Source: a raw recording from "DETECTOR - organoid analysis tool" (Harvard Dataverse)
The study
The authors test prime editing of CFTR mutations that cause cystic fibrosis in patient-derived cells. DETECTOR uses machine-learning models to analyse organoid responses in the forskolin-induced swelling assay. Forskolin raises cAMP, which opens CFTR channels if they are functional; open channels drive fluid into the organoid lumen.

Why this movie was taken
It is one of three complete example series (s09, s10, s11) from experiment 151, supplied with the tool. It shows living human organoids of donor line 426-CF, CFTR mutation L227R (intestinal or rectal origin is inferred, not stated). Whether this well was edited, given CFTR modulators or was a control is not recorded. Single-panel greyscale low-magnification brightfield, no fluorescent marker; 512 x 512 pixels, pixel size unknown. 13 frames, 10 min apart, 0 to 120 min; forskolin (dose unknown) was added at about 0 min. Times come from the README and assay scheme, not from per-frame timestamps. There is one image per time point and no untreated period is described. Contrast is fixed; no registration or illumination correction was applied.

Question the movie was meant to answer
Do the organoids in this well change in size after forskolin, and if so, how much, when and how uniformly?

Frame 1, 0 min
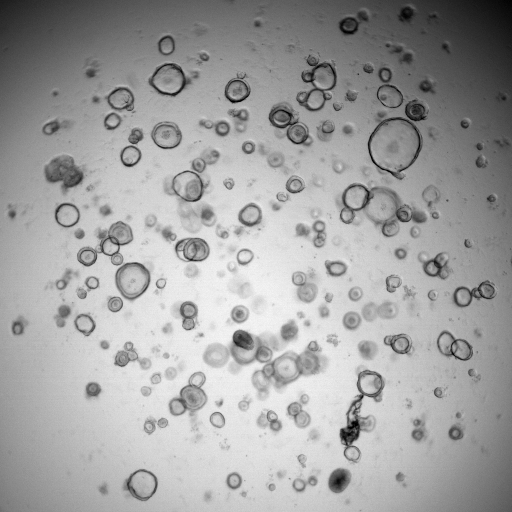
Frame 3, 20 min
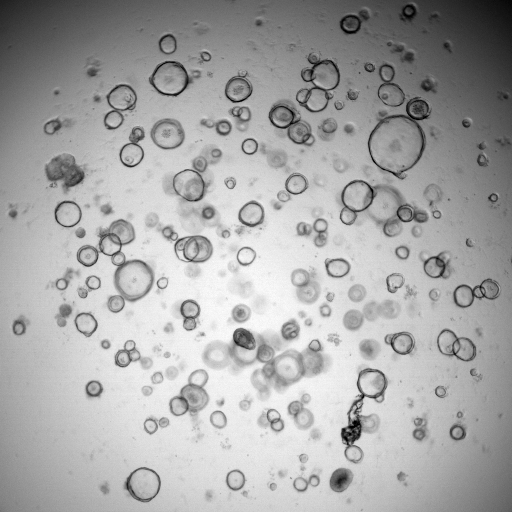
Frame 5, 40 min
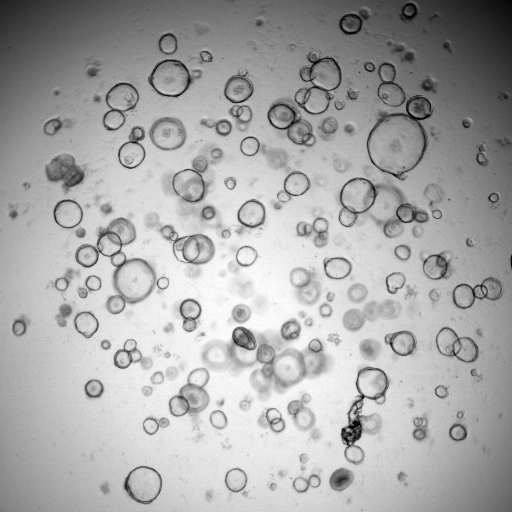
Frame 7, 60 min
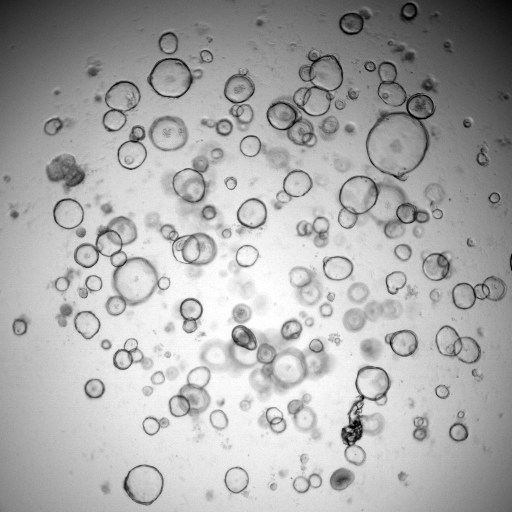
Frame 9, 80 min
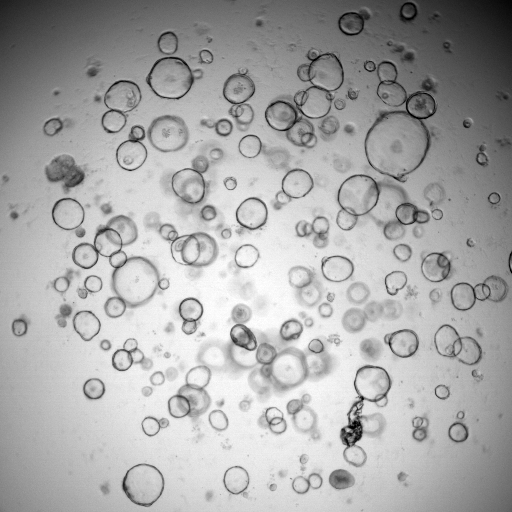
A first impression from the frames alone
Fluid volume is added at a nearly constant rate for two hours although the walls stretch. The noted median diameter gains (about 13, 10, 7, 6, 4 and 4% per 20 min) convert, for spheres, to nearly equal volume steps with perhaps a slight late decline. If tissue volume is conserved, outer-volume gain equals net fluid entry. Flow therefore seems tied to a fixed number of pumping cells, not to the growing surface area, and rising wall tension does not clearly stop it. Across organoids, the largest cyst gained about the same absolute diameter as several medium cysts, which suggests similar flow per starting area. Together these observations suggest a simple rule: each cell pumps at a set rate, and geometry explains most of the slowing. Percentage area, the usual assay readout, would then partly measure starting size and cell density as well as CFTR function. The constant-rate rule is inference from by-eye outlines.

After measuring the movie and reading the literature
Swelling organoids fill at nearly constant rate
After a drug that switches on fluid secretion, 122 of 143 sharply outlined patient-derived organoids followed a steady gain in volume better than three other simple growth laws over two hours, so the slowing of their growth in diameter is mostly geometry.

What cannot be tested comes first: there is no inhibitor, unstimulated or dose movie, cells cannot be counted, and wall tension was not measured. So 'each cell pumps at a set rate' is untested. What can be tested is how volume rises and whether flow follows the stretched area.

Forskolin opens CFTR and drives fluid into the lumen. I traced 159 organoids in three wells of one donor line; 143 passed filters. Assuming spheres, steady volume gain fitted better than exponential, diameter-linear or area-linear growth in 122 of 143, or 125 with the outer edge. In the main well each 20-min step added a median 15 to 18% of the total gain. Individuals are less exact: all six steps lay within 25% of equal in 93 of 143. Outer edge, darkest line and lumen edge agreed, and synthetic rings under five laws were told apart, so tracking did not create the result. Height is unseen, and projection with progressive flattening could still distort volumes.

Constancy is not strict. The last 40 min ran at a median 0.87, 0.94 and 0.96 of the first 40 in the three wells; 102 of 143 were slower late than mid-way, and 14 fell below 0.6. Some truly bend over.

Flow per current wall area meanwhile halved. A source fixed at the start and an area-dependent source fading on a shared clock could both give that average. They differ across organoids: under the second, those that stretch more should keep their rate. Simulated on the same organoids, that predicts a slope of 0.99 to 1.55. Observed was 0.00 (CI -0.29 to 0.25), and 0.22 (-0.22 to 0.66) without the first two frames. Single wells are weaker: s10 with early frames dropped does not exclude 1. A fade tied to each organoid's own stretch is also not excluded.

I infer that secretory capacity is mostly set at the start. Flow rose with starting diameter to a power of about 2.2 to 2.7, near area and near apparent wall volume, which 3-px walls cannot separate, with wide scatter. Percentage swelling tended to be lower in larger organoids, but not significantly in s10 with the outer edge.

Further limits: treatment unknown, frame-1 walls ambiguous, and a sample chosen for sharp outlines in the last frame. The source paper could not be opened. The nearest opened work fits linear area rates to tracked nasal organoids; the volume law and stretch test are what remain, from ten searches of open papers only. A forskolin dose series with counted nuclei would be decisive.

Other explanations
1. Flow proportional to current area with drive fading on a shared clock. For: can give the same mean curve. Against: predicted slope 0.99-1.55, observed 0.00. A fade that depends on each organoid's own stretch and cancels its area gain is not excluded. About 0.2 together.

2. Supply limit outside the epithelium (gel, medium). For: could hold flow constant. Against: flow scales nearer area than diameter (CV of Q/D0 0.57-0.73 versus Q/D0^2 0.38-0.45). About 0.05.

3. Artefact of blur, thick walls, flattening or tracking. For: frame-1 ambiguity; height unseen. Against: synthetic recovery, three edges agree. About 0.05 for linearity, more for the exponent.

4. Selection of swellers in the last frame. True by design; nothing is claimed for blurred or non-responding organoids. With starting diameter at least 14 px the exponents are 1.9, 2.6, 2.1.

5. Pressure or stretch as a general brake. Against: late/first rate not significantly related to fold swelling (rho -0.23, -0.05, -0.13), though all three are negative. For: 14 of 143 fall below 0.6 and some clearly bend (s09 no. 36); one s10 case (no. 44) is a tracking failure.

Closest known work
PMC9603984 (opened, passages read), nearest: tracks individual nasal organoids over 13 time points and fits a linear regression of estimated surface area to give a swell rate. Same: per-organoid constant rate. Left as new: volume rather than area is the linear quantity (area-linear best in only 18 of 143), the stretch test, and the size scaling.

PMC10937908 OrgaSegment (passages): individual swelling is heterogeneous, 'partially due to small or nonviable structures'; pre-swelling can lead FIS to underestimate rescue. No volume kinetics in the passages read.

PMC13763470 (passages): swelling versus fraction of competent cells, 24 h area endpoint; no constant-volume law in passages read.

PMC9171199, PMC8699884 (passages): forskolin swelling; no volume-rate law in passages read.

PMC11999871 (passages): lumen volume and tension in intestinal organoid shape, not secretion rate.

PMC9529276 (opened): no match to terms sought.

Older kidney-cyst secretion physiology expressed per wall area is recalled, not retrieved.

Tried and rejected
Circle Hough seeding missed large outlines, so seeds were placed by hand. The first stretch test crashed on an indexing error and was rerun, then given a power check, a version without early frames and per-organoid counts. Tracker-imposed linearity was rejected by synthetic rings. Exponential, diameter-linear and shared-clock area laws were rejected for most or for the pool. Strict constancy was rejected: a small late decline is common. Separating wall volume from area was not possible. An earlier wording, 'linear to about 15% in most', was replaced with counted thresholds.

